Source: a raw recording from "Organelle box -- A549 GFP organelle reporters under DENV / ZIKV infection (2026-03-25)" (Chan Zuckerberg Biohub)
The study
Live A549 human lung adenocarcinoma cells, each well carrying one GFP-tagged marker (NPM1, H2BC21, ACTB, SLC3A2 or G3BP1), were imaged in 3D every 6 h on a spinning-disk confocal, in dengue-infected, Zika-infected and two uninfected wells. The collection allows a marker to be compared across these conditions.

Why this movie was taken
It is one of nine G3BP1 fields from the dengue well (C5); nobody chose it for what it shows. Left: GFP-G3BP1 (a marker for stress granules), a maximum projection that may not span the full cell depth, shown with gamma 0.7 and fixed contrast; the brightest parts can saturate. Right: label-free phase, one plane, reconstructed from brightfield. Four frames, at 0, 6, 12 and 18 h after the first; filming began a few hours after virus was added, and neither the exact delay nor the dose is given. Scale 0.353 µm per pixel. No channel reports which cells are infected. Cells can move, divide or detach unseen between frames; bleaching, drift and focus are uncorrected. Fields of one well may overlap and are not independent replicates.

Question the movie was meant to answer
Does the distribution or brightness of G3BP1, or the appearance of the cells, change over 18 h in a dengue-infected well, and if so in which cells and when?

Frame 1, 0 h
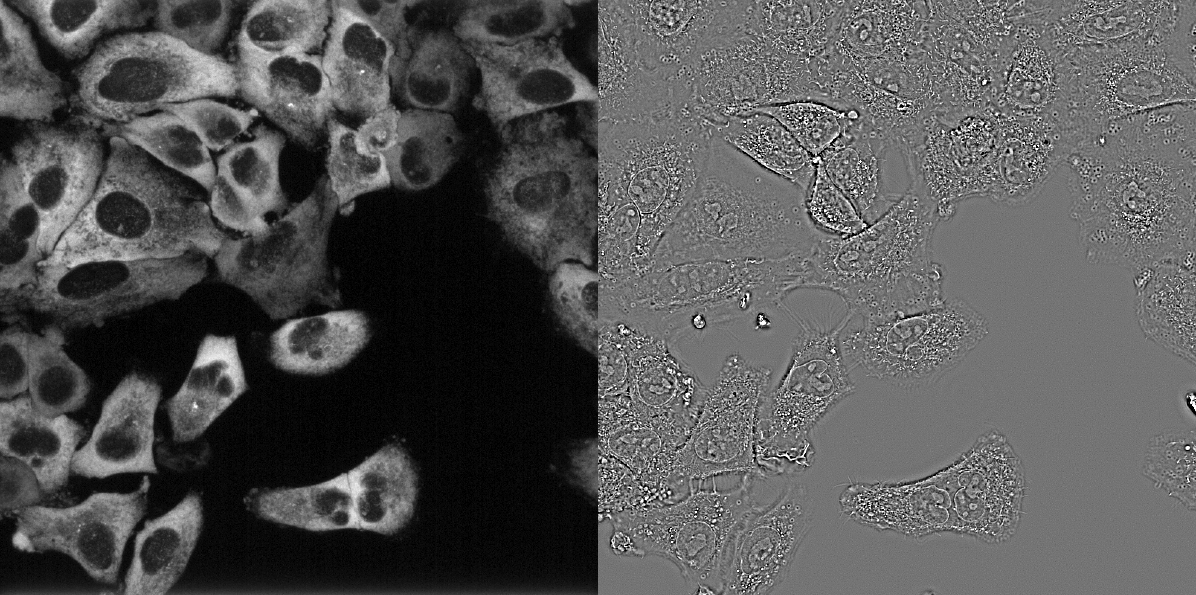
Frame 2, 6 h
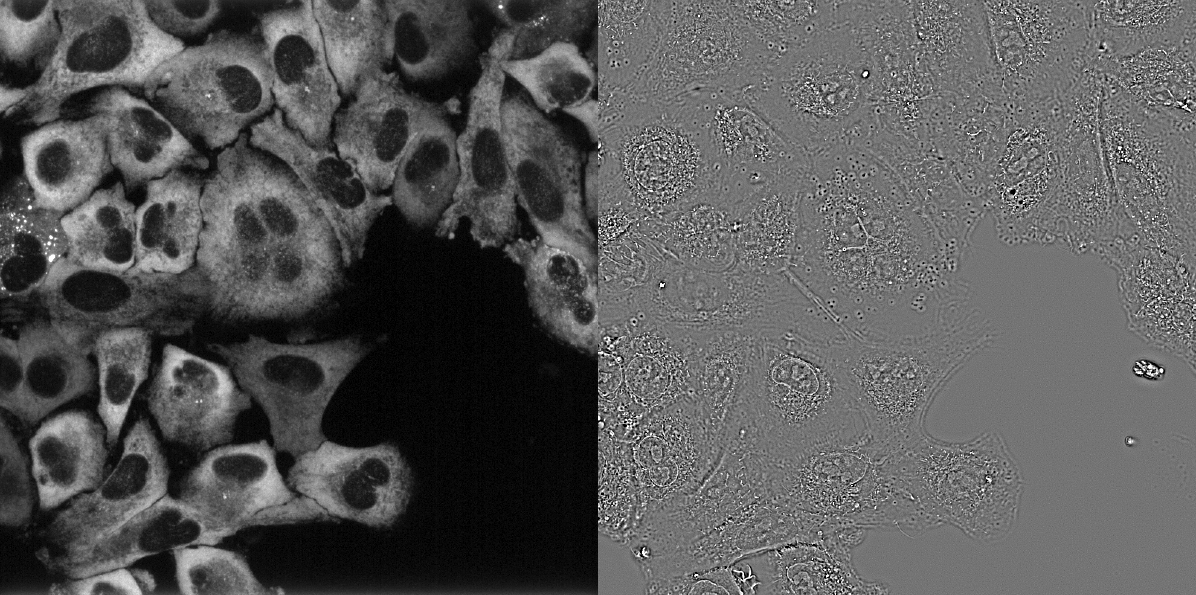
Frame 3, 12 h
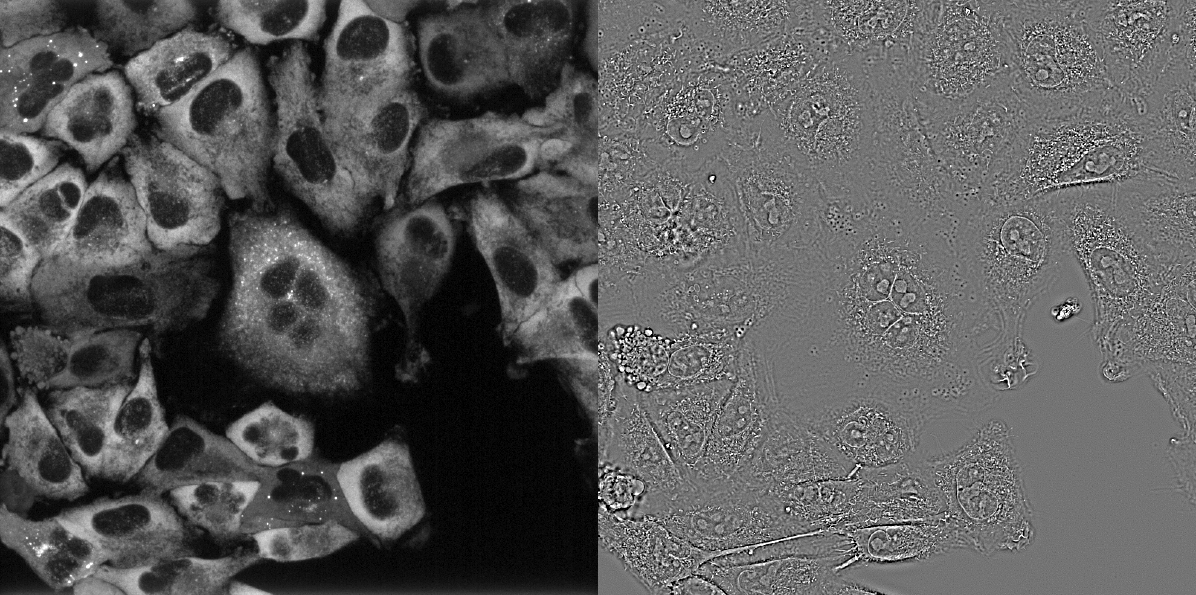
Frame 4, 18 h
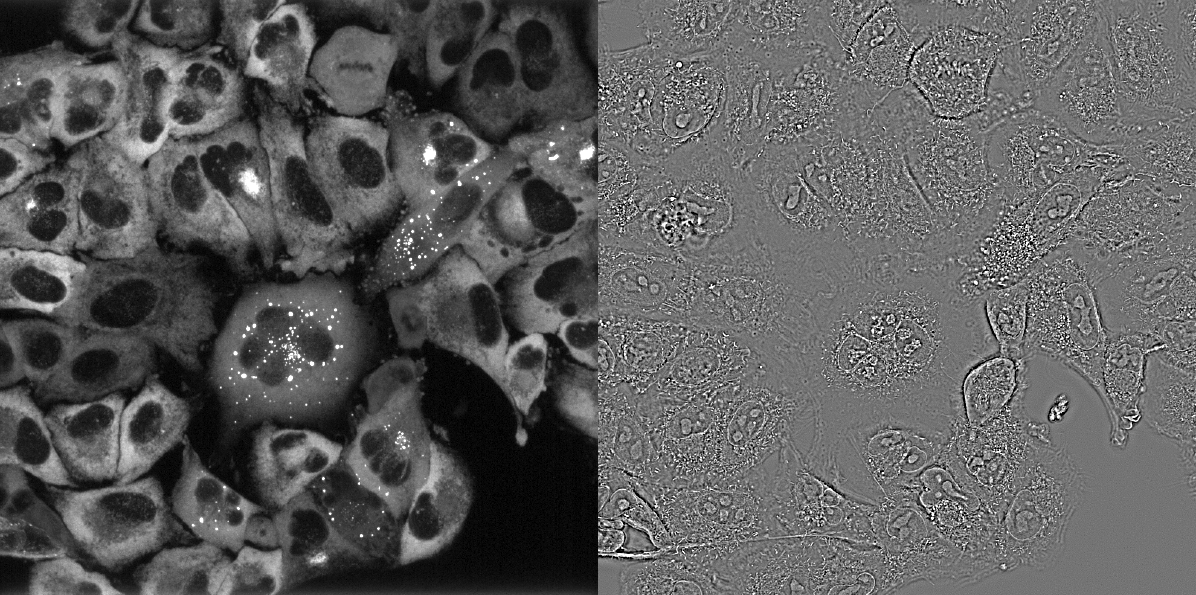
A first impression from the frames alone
Condensates shift from scattered puncta to a centre-weighted granule field. At 12 h fine G3BP1 puncta spread through much of this cell, including the outer cytoplasm, with one brighter cluster at the meeting point of the nuclei. At 18 h the granules are densest at that point and around the nuclei, and the outermost cytoplasm is nearly empty of them. Ripening in place would not by itself favour the centre. In other cells stress granules can move along microtubules toward the centrosome, and a cell with four nuclei may cluster its centrosomes there. Inward transport followed by fusion is therefore a reasonable guess. Faster growth in the thicker centre, or a central viral replication zone, would look similar at 6 h spacing.

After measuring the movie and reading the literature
Dengue-well granules gather around the cell centre
In one four-nucleus cell (1 of 1 followed) from a dengue-treated well, faint G3BP1 specks spread through the cell at 12 h give way at 18 h to bright granules concentrated between and around the nuclei, but three snapshots cannot show whether granules moved inward or new ones formed there.

One cell was followed, so this is a case, not a rate. The tests that would decide the mechanism (fast imaging, 3D thickness, centrosome and infection markers, microtubule disruption) cannot be run on these files.

The tetranucleate cell is recognisable by its nuclei at 6, 12 and 18 h. At 6 h G3BP1 is diffuse. At 12 h about a hundred faint puncta lie through the cytoplasm, plus a bright cluster where the nuclei meet. At 18 h a similar number of much brighter, round granules sits closer in. Mean distance from the meeting point falls from 16.7 to 12.4 µm, while placement following diffuse GFP gives 18.6 and 17.3 µm. Rank-matched comparison agrees, so thresholds and saturation do not create it. A maximum projection samples more depth in thick regions, so cell rounding could contribute.

Several measurements weaken the step to "carried inward and fused". The centre was already the most enriched place at 12 h, and the share of punctate signal within 5 µm did not rise (17%, then 16%); the gain is at 5-10 µm. Outside an 8 µm central knot, distances from the meeting point do not differ, although a weaker shift remains with the nuclear centroid as centre. Granules at 18 h are equally large near and far, and outer signal also rises. Transport without fusion, or dissolution at the edge with growth inside, remains possible.

Four nuclei are not required. Cells in another dengue field and two Zika fields show a juxtanuclear knot with scattered granules. At 18 h, 13 of 21 automatically grouped granule fields contain a dense knot and 8 do not, with a cut-off chosen afterwards. A third dengue field shows clouds but no granule group. One Zika cell appears to show the central cloud first, the opposite order. The single uninfected field opened has no granule groups but many cells with a small juxtanuclear G3BP1 spot. That this marks the centrosome is inference.

At 18 h the cytoplasm is unusually smooth while neighbours' is not, and nuclei look clumpier in phase. The cell has changed state; infection, host RNA decay, approaching mitosis and early death are all untested. Wild-type A549 cells make small round RNase L-dependent bodies after dsRNA, a possible identity.

Scattered foci later gathering near the nucleus are known stress-granule behaviour, and G3BP1 near flavivirus replication sites is reported but disputed. The record and papers read do not report this time course. It is a confirmed, modest new case of a known kind, cause undecided.

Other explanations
1. Inward microtubule transport with fusion (the first reader's idea), about 25%. For: published for stress granules; loss of edge puncta. Against: no size gradient toward the centre and outer signal rises; outside the knot, distances from the meeting point are unchanged, though not with the other centre. Transport without fusion is not excluded. The nocodazole/dynein test cannot be run.
2. Recruitment to or retention near a central flavivirus replication zone, about 15% as sole cause. For: G3BP1 colocalised strongly with ZIKV dsRNA/NS5 in Huh7; juxtanuclear clouds in virus wells. Against: G3BP1 not enriched in ZIKV or WNV replication organelles in RNase L-knockout A549. No infection marker.
3. Thickness or projection alone, about 10%. For: the cell may round up, and the projection samples more depth centrally. Against: 18 h puncta are far more central than diffuse GFP (12.4 against 17.3 µm), but diffuse GFP in a maximum projection is a weak measure of thickness.
4. Mitotic entry or early death reshaping the cell, about 5%. For: smooth cytoplasm, clumpy nuclear phase texture. Against: mitotic cells seen carry no granules.
5. Saturation or threshold artefact: rejected for position by rank-matched tests; intensity ratios remain affected.

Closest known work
Nearest: PMC3132543 (opened; review): small stress-granule foci form at onset, move on microtubules, coalesce and end perinuclear, with dynein involved. Same: early small foci, later perinuclear granules. Differs: mainly chemical stress, larger granules perinuclear. Left as new: only that one cell in a dengue well shows a like sequence over 6 h, without a size gradient.
PMC3216988 (abstract only): small diffuse granules coalesce near the nucleus under arsenical stress.
PMC7008361 (opened): RNase L-dependent bodies, small, round, liquid-like G3BP1 granules in A549/U-2 OS after poly(I:C); no perinuclear shift in the passages read.
PMC10830107 (opened): A549; stress granules in 10% of ZIKV-infected RNase L-knockout cells; G3BP1 not enriched in replication organelles; fixed cells, no radial time course in the passages read.
PMC6613768 (opened): ZIKV in Huh7, G3BP1 colocalises with dsRNA/NS5; about 10% of cells show granules (TIA-1); fixed.
PMC13336449 (opened): G3BP1-containing subgenomic-RNA condensates about 1 µm across and perinuclear replication compartments; no radial time course in the passages read.
PMC8177694 (opened): DENV-2 in A549, DENV mRNA escapes RNase L; G3BP1 position not discussed in the passages read.

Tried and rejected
- Threshold artefact: rank-matched tests keep the shift, but signal-weighted radius shifts less.
- Choice of centre: the overall shift survives; whether anything changes outside the knot depends on the centre.
- Global focus change: other cells' texture barely changes. Bleaching was not measured, but would not brighten granules.
- Thickness: diffuse-weighted and cytoplasm-only nulls do not explain 18 h; the organelle-rich zone null nearly does. True thickness untestable.
- Larger granules at the centre: no gradient.
- Four nuclei as a requirement: rejected, other cells show a knot.
- Knot in every granule cell: rejected, 8 of 21 groups lack one.

